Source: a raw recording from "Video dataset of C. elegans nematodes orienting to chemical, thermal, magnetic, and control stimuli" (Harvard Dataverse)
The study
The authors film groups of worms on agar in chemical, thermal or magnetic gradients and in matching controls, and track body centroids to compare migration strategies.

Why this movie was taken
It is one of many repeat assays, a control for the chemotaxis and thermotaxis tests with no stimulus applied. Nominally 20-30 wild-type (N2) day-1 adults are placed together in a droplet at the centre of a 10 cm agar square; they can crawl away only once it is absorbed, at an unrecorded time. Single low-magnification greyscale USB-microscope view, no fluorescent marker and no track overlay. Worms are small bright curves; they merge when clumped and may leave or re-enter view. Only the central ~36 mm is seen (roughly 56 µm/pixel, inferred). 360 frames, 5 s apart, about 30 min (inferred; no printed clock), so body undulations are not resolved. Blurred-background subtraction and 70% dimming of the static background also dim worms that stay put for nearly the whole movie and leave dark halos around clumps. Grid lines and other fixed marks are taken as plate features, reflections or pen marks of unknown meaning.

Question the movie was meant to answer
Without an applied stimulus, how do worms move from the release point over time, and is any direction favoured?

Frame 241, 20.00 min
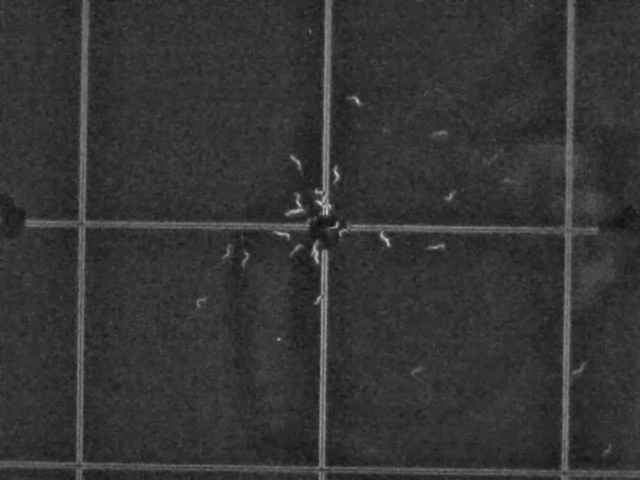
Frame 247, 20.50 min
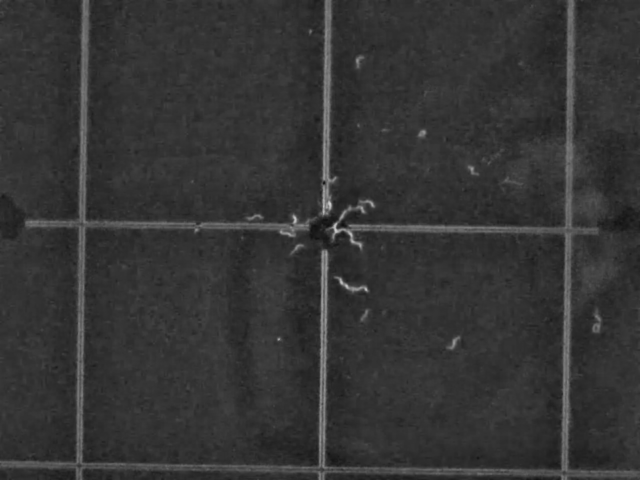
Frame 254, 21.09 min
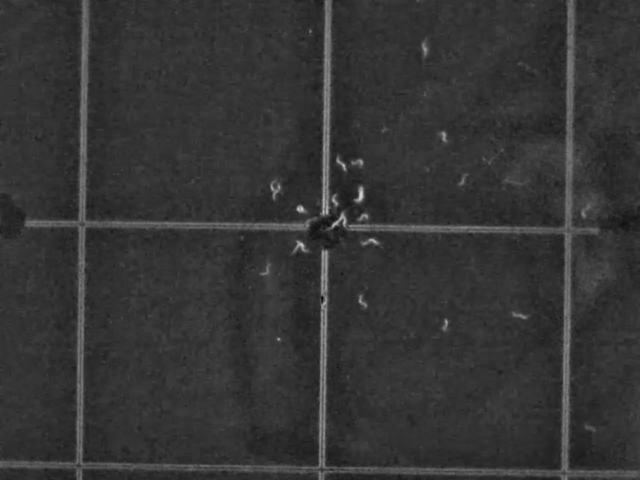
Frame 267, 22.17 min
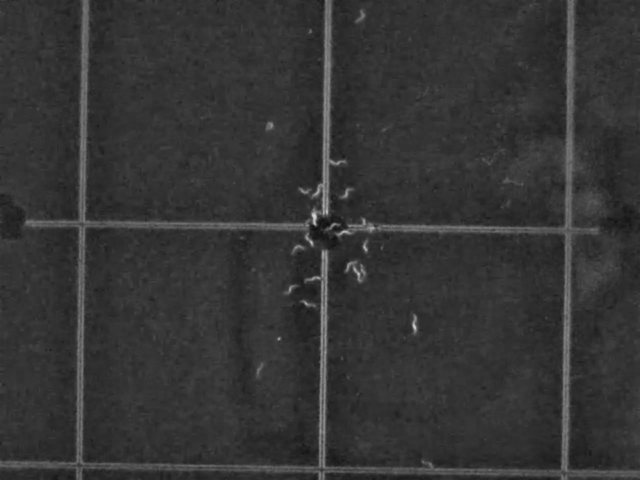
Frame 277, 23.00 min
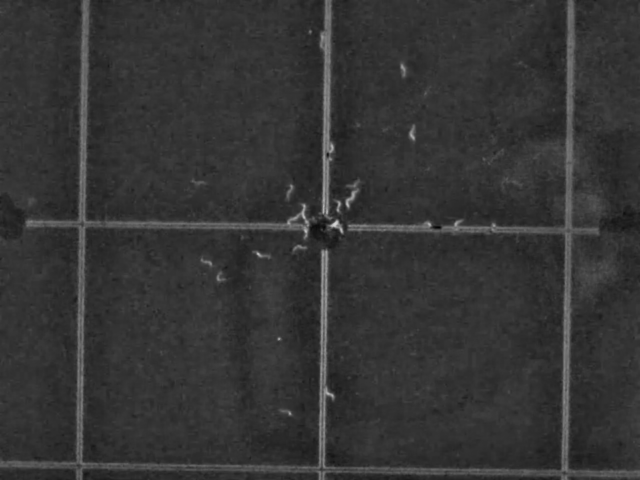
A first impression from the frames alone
Single worms circle repeatedly with a lasting individual turning sense. Seen: one apparent worm closes roughly a dozen counterclockwise loops, 3-3.5 mm across and about 45 s each. One interruption occurs near 25.5 min, and the circle centre drifts only a few millimetres. Other worms loop clockwise at the same time, so a plate-wide cue or camera rotation is unlikely. Known: worms crawl on one side, so unequal dorsal and ventral bending curves the path. Inference: each worm carries a steering bias that lasts many minutes, survives at least one interruption, and returns it home without reversals. The background's gradient-migration framework does not describe this.

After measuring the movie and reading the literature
A worm circles one way for ten minutes
On a plate with no stimulus, what appears to be one worm crawled about ten counterclockwise loops, roughly 3-4 mm wide, over ten minutes and kept that sense through at least three stops or reversals, while other worms on the plate looped clockwise; this was seen in one worm in one of six movies.

Worms crawl on their sides, so a steady imbalance between dorsal and ventral bends should draw a circle. This control movie shows such circles. From frame 240 to the end, ten minutes, what appears to be one worm makes about ten counterclockwise turns, with 98-100% of turning steps in one sense, 45-47 s per loop and 56-79 px across. It is one worm in 1 of 6 movies; none of the other five shows a comparable one.

The decisive tests are missing. Body side cannot be seen and no worm was flipped, so the dorsal/ventral cause is untested. The test that could be run, whether worms in general keep their turning sign across interruptions, does not support a general rule: across five settings, 10 of 11, 20 of 21, 27 of 37, 32 of 47 and 23 of 25 pairs agree, and only two beat the within-movie null. The main movie's mostly clockwise runs account for much of the agreement.

What is seen holds with corrections. The worm stops or reverses at least three times (239-240, 266-273, 306-310) and resumes counterclockwise each time. The reader counted one interruption and said it returned 'home' without reversals; neither is right. Identity is continuous for 240-283 (one grid-line frame apart) and 313-360 and inferred across four brief exits; a swap at 300-303 is possible. The longest unbridged piece is about 4.65 turns in four minutes. Measuring frame by frame rules out the projection as the source of the loops.

Clockwise loops occur at the same time (frames 234-263 and 256-281), which excludes camera rotation or a shared rotating cue. Within smooth runs, curvature persists beyond a step-shuffled control in 3 of 6 movies (main, LINCTRL_4, LINCTRL_9); it fails in LINCTX_3, and two movies have too few runs. Tracks of 0.8 turn or more appear in 3 of the 5 other movies.

A steering offset is the best explanation for this animal. Following a surface cue or its own track is less likely: successive loops sit a median of 12, 9 and 5.5 px from the previous path, and the last does not exclude it.

The dataset record does not mention circling; the preprint could not be opened. The nearest paper opened, Costa et al. 2024, already describes wild-type runs with ventral bias and curved paths several body lengths wide, and loopy dorsally biased states. What remains is a single example of one sense held for ten minutes, a new case of a known kind.

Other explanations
1. A local surface cue, or following its own track. Partly tested: successive loops in frames 322-349 lie a median of 12.3, 9.4 and 5.5 px (0.7, 0.5, 0.3 mm) from the previous loop's path, so early loops do not retrace it; the last is close enough that track-following is not excluded. Circle centres shift by a few mm. About 12%.
2. Several animals stitched together. The two continuous stretches each show 2.8 or more turns counterclockwise; only the ten-minute span depends on bridging four exits. About 8% that the ten-minute claim is wrong for this reason.
3. A body defect or roller-like twist in this one worm. It crawls fast and reverses; twisting cannot be seen. About 5%.
4. Memoryless random turning. Excluded for the focal worm (98-100% same-sense steps).
5. Camera rotation, aliasing, or a plate-wide rotating cue. Excluded: fixed grid, about 34-40 degrees per frame, opposite senses at once.
6. Plate-wide handedness. Main: 60 clockwise, 23 counterclockwise runs; LINCTRL_9: 16 and 32; LINCTRL_4: 10 and 22. Runs from the same worms are not independent, so this can be neither claimed nor dismissed. A plate bias would not explain the counterclockwise focal worm on a mostly clockwise plate.

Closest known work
Nearest: PMC11317559 (Costa et al. 2024 PNAS), opened at passages. Fast 'narrow runs' of wild-type worms give ventrally biased curved trajectories with a diameter several times body length and a period far longer than the body wave; a dorsally biased slow state gives smaller loopy paths. Same: circling from a bend bias at a similar scale. Different: behavioural states, and in the passages read no individual followed for ten minutes in one sense through reversals. Its supplement was not seen.

PMC2982830 (Stephens et al. 2010), opened: continuous curving between sharp turns, with non-monotonic orientation correlation within runs. No individual handedness in the parts read.

PMC3818405 (Peliti et al. 2013), opened at passages: directional persistence off food over tens of minutes; suggests body curvature might convey path curvature. Straight dispersal, not loops.

PMC3391229, PMC5662291 and PMC5057085, opened at passages: trail geometry, diffusive search and identity tracking; nothing found on lasting path handedness.

Pierce et al. 2005 (turning bias and chemotaxis): seen only as a reference, not opened.

Left as new: one example of a long-held individual sense.

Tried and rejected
- First tracker fragmented fast worms and missed the focal loop; replaced by turn-predicting linking plus hand linking. The automatic tracker still joins no more than about 1.2 turns of the focal worm at a time.
- General sign persistence across interruptions: five settings, not robust. An earlier correlation test gave r = 0.83, p = 0.025 on 11 pairs; for the same pairs the sign test gives p = 0.34, so the claim is not kept. A still earlier run gave r = 0.82, p = 0.03 on 6 pairs in the main movie and -0.47 on 7 in LINCTX_3.
- Within-run persistence in LINCTX_3: p = 0.037 by permuting runs but below the step-shuffled limit; not counted as positive.
- Within-run result for LINCTRL_7 and LINTTX_5: too few runs.
- Could processing have made it? Colour projections could merge animals, so turns were measured frame by frame. Background subtraction dims worms on grid lines and at the edge; it causes gaps, not loops.
- Early counterclockwise tracks (frames 133-228) could not be tied to the focal worm.

